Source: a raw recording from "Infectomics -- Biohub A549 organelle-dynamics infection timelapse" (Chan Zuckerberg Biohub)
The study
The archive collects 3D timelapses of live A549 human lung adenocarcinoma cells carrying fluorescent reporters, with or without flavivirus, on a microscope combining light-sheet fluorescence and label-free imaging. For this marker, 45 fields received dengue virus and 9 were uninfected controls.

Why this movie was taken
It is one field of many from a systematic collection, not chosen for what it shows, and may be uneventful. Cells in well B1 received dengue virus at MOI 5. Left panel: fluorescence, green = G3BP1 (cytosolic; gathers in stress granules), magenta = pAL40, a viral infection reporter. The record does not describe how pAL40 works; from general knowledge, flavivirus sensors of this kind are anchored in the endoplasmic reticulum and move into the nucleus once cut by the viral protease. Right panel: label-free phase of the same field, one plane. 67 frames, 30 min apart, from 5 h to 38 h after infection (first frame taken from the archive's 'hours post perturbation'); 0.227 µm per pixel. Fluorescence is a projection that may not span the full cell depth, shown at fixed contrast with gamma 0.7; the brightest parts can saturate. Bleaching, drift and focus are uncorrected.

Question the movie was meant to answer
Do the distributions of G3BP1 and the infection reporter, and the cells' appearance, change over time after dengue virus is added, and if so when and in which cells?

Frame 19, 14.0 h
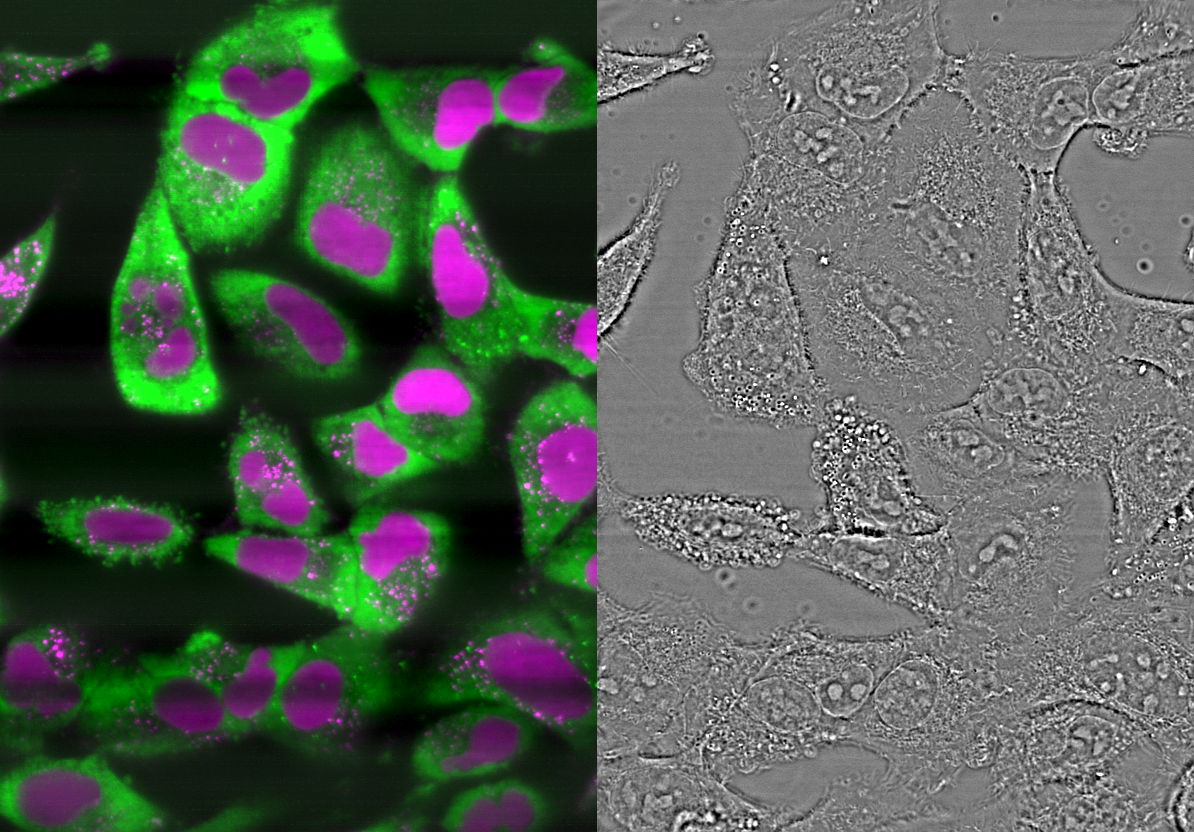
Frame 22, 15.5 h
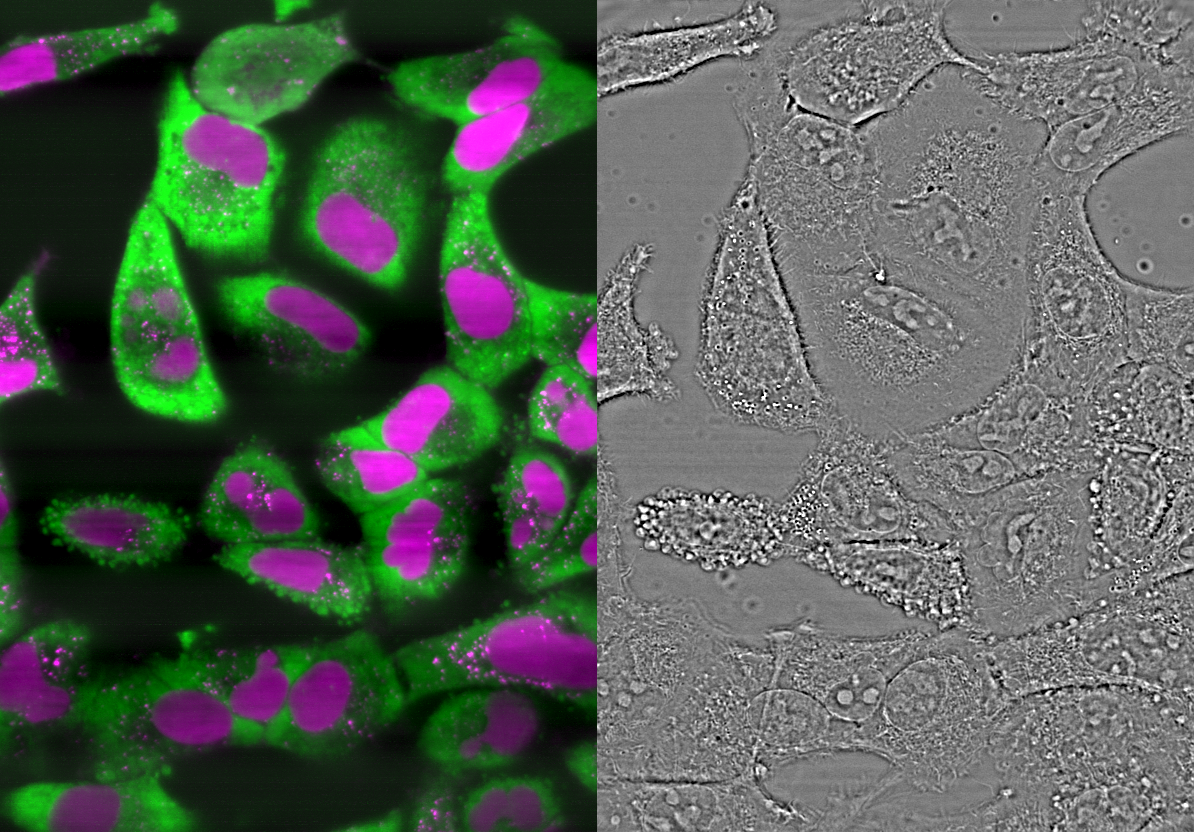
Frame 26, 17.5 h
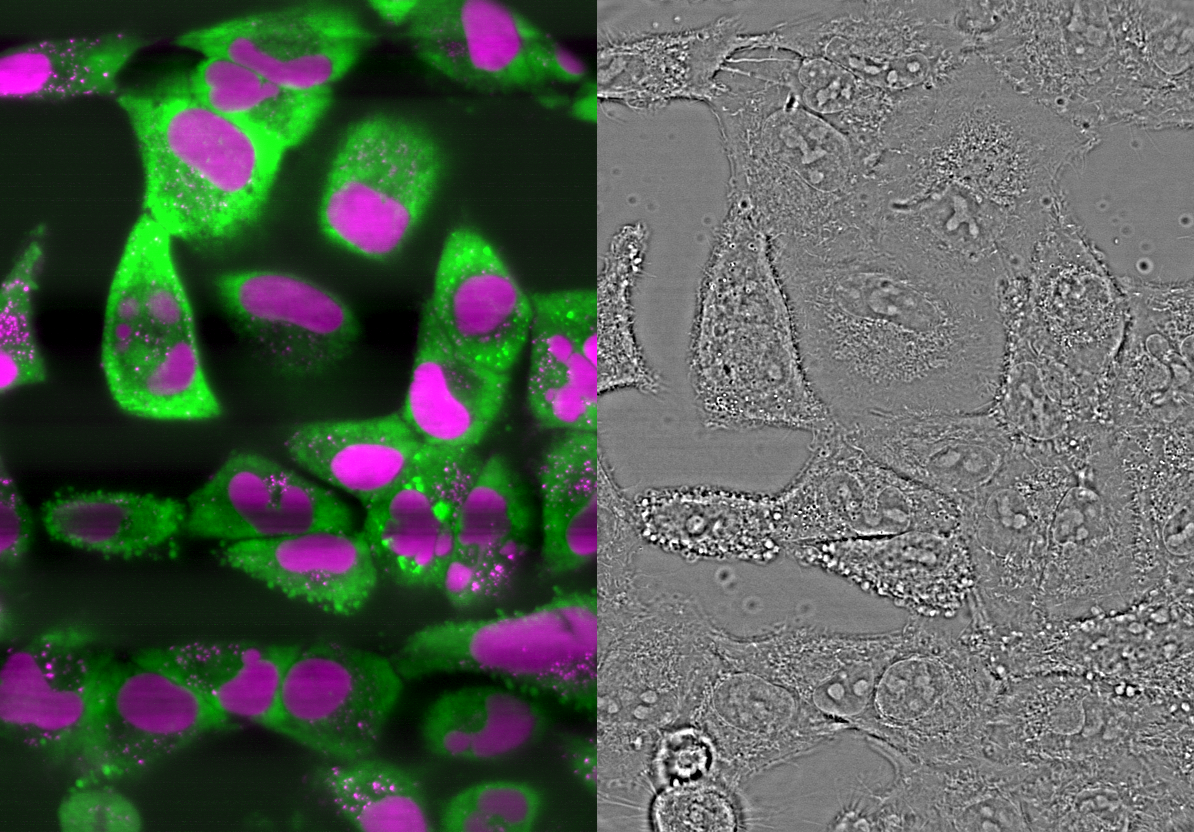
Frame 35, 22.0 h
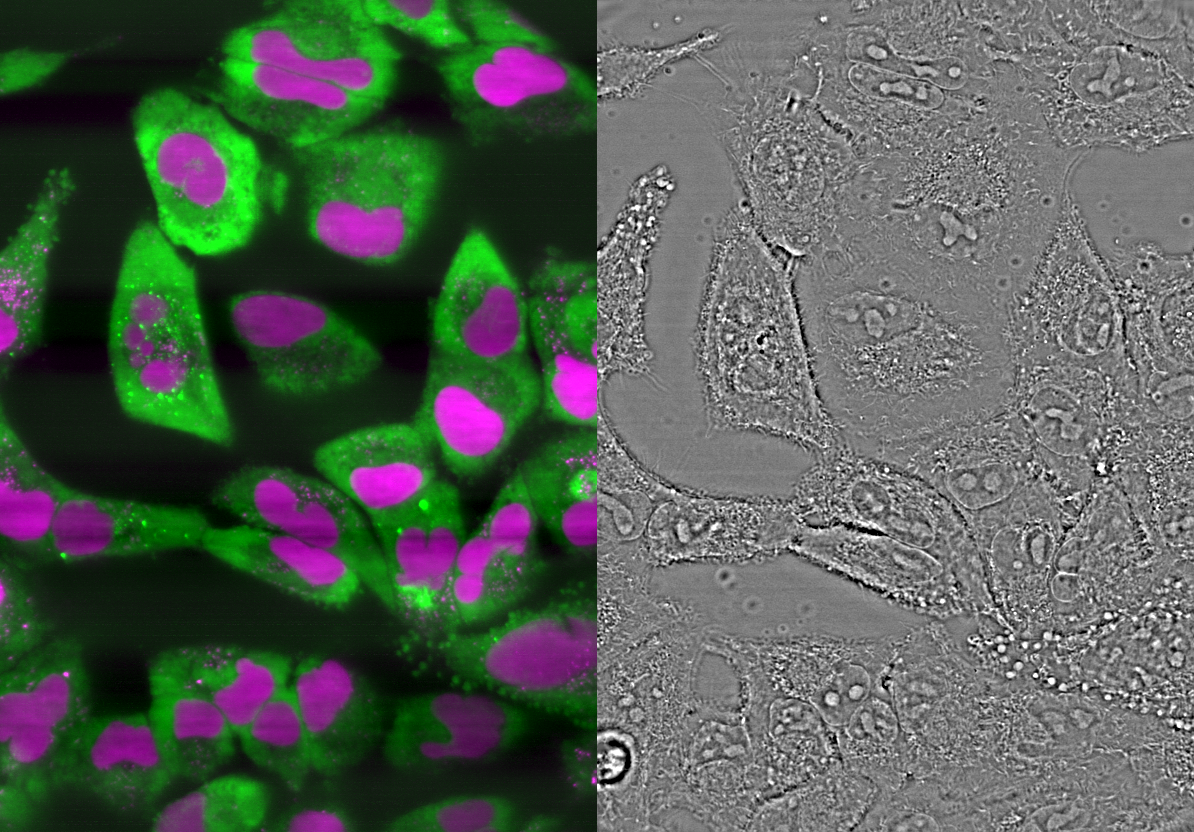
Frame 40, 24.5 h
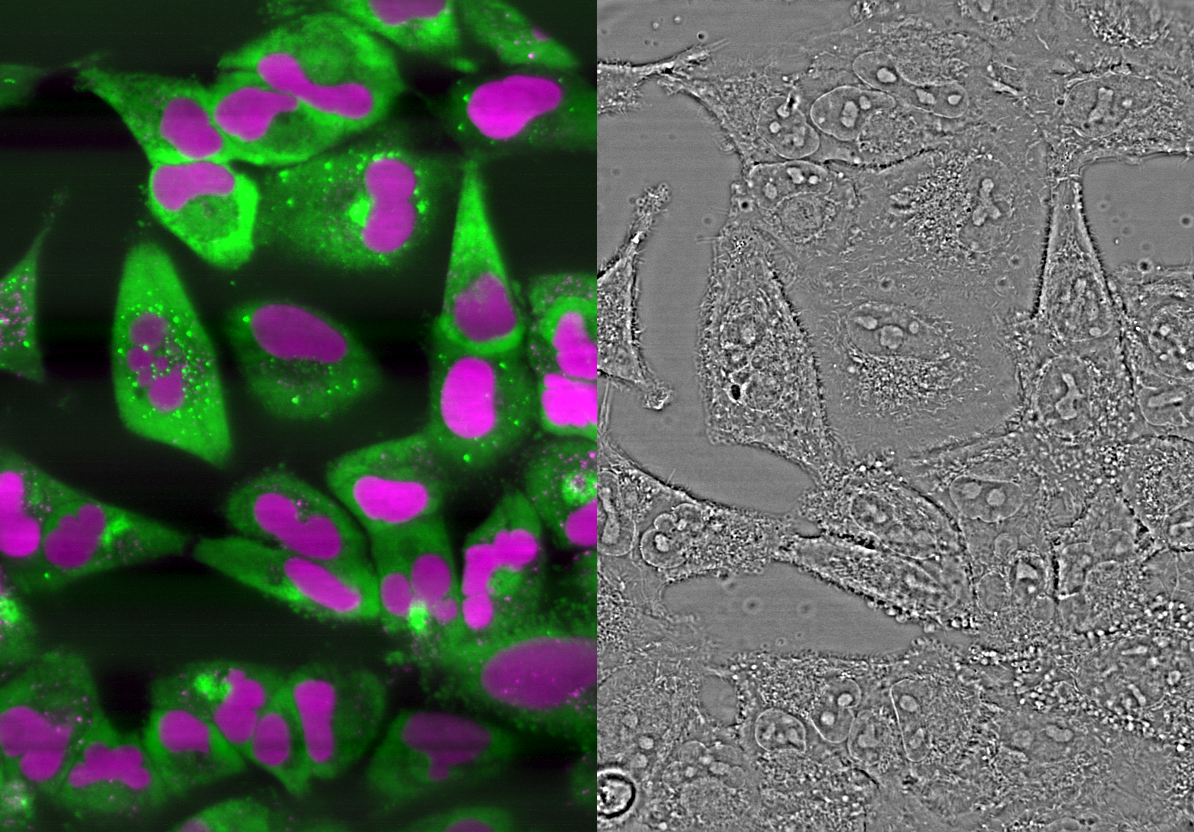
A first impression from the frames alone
The cell that cycles stress granules then loses much of its nuclear infection reporter and divides, while its neighbour stays bright. Seen: the nuclear pAL40 of the elongated cell is among the brightest in the field at 12.5-14.0 h, then falls through 17-22 h and is among the dimmer nuclei by 24.5-28.5 h. The touching neighbour below stays near saturation, which argues against bleaching alone. The elongated cell then divides at 29-29.5 h. Earlier notes treated its signal as simply persisting. Inference: repeated translation arrest may reduce viral protease or reporter synthesis, possibly marking partial control of infection. Nuclear flattening, reporter turnover or a change in depth could also dim it.

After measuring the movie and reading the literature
Infected cell's reporter fades before it divides
One dengue-exposed cell out of 30 tracked made three waves of stress granules, lost about two thirds of the infection-reporter brightness in its nucleus over some 16 hours and then divided, but nothing here shows that the granules caused the loss or that the infection was controlled.

What could not be tested comes first. No 3D stack, viral antigen or translation readout is available, so neither the cause of the fading nor control of infection can be shown. The one causal test possible here, whether granule-rich cells later lose reporter, was not significant after controlling for uneven light (partial correlation -0.47, p 0.10, 13 cells).

What is seen concerns one cell. It filled its nucleus with the infection reporter early. At 11-12.5 h it built large G3BP1 granules, dissolved them, made smaller ones at 14-15.5 h and a brief third set at 17.5 h. Its nuclear reporter peaked at 12.5 h and fell from a median of 0.84 to 0.26 by 28.5 h. It rounded at 29 h and divided.

Imaging shaped part of that curve. A horizontal dark band covered part of the nucleus until the field shifted by about 62 pixels at frames 40-42, when the reporter seemed to recover and the band moved onto the neighbour. In well-lit rows the fall remains: 0.90, then about 0.43, then about 0.29. Bleaching is unlikely, as most tracked nuclei brightened: 1 of 30 lost more than 0.5 log2 units, and 1 of 13 under the well-lit restriction. The outline did not expand, but an incomplete projection or a change in depth is not excluded.

The contrast with the neighbour needs amending. It stayed near saturation only until about 24 h, then fell by about a quarter to a third even in well-lit rows, beginning with its own single granule episode. It became vacuolated by 27.5 h and died at about 31.5 to 33.5 h. The faded cell's daughters were still present at 38 h, with reporter at 0.24-0.26 against 0.03-0.15 in a few control nuclei, so infection was not shown to be cleared.

Several results count against a granule cause. Only 1 of 7 granule-rich cells fell strongly. The uncorrected correlation (-0.47, p 0.009) was not significant in either other infected movie alone. Most of the fall came after granules had gone. The automatic granule score also misjudged the neighbour. The leading alternative is a finite reporter pool that filled, ran low and turned over: cytoplasmic puncta thinned in parallel, and median nuclear reporter falls late in all three infected movies.

No paper accompanies the record. The nearest published sensor rose linearly over its imaging period, and sporadically oscillating granules in dengue infection are already mentioned in print. The fading of one cell before division is what remains; its meaning is undecided.

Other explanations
1. Ordinary exhaustion and turnover of a finite reporter pool, independent of granules: median nuclear reporter falls late in all 3 infected movies (main 0.46 to 0.29 from frame 50 to 66), and this cell filled first in its movie. Against: others that filled early did not fall as far. About 0.4, the leading explanation.
2. Granule-linked or general translation arrest lowering reporter synthesis: about 0.2; dengue also represses host translation without granules.
3. Lower viral protease or restricted infection: about 0.1. Survival and division of one cell and death of one neighbour (frame 58) is not a test.
4. Depth, projection or nuclear shape: the archive projection may not span the cell, and the nucleus is indented and partly overlain at frames 28-44. Outline area does not rise and cytoplasmic G3BP1 recovers (0.46 at 44-45) while the reporter stays low, which argues against it. About 0.15.
5. Light-sheet shadow alone: contributes, but the fall remains in unshadowed rows. About 0.05.
6. Bleaching alone: 24-frame neighbours mostly brightened; median +0.36 log2 over frames 16-20 to 34-38 without this cell. About 0.02.
7. Wrong cell followed: unlikely, followed by eye in near-consecutive frames.
Explanations 1-3 can act together and are not separable here.

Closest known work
Nearest: PMC9640912 (opened by search words), an ER-anchored, protease-released NLS reporter filmed during DENV infection of U2OS cells. Same: nuclear entry from about 8 h, none in mock. Differs: linear increase over the imaging period (20 h series); no fall, granules or division in the passages read. Left as new: a sustained fall in one cell followed by division.
PMC5225315 (opened by search words): DENV represses host translation, uncoupled from stress granules; mentions earlier finding of 'few sporadically oscillating SGs' in DENV-infected Huh7 cells. So granule cycling itself is not new. Differs: no protease reporter followed against granules.
PMC4697809 (opened by search words): live single-cell DENV and interferon imaging in A549; interferon can act on already infected cells early. Same: cell line and heterogeneity. Differs: reporter virus; no granules in the passages read.
PMC5826272 (not opened, search result): extreme cell-to-cell variation in viral RNA abundance.

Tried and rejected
Raw nuclear curve at face value: rejected, since the rebound at frames 40-44 and the neighbour's simultaneous drop partly trace to a dark band and a field shift. Flat-field from nuclei carried across the shift: ratios 0.63-1.32, too scattered. Puncta counts at two thresholds pick up touching cells and non-granule spots; the neighbour is a known false positive. Granule correlation over 30 tracks: nominally significant but shadow-uncorrected; with correction p 0.10, n 13. Event-aligned test: -0.09 log2, 65-67% of tracks negative, no significance test run. Two other automatically flagged steep falls, main (224,160) from frame 39 and other4, well A3, (15,638) from frame 49, were not checked by eye; the first spans the field shift, the second is at the edge.

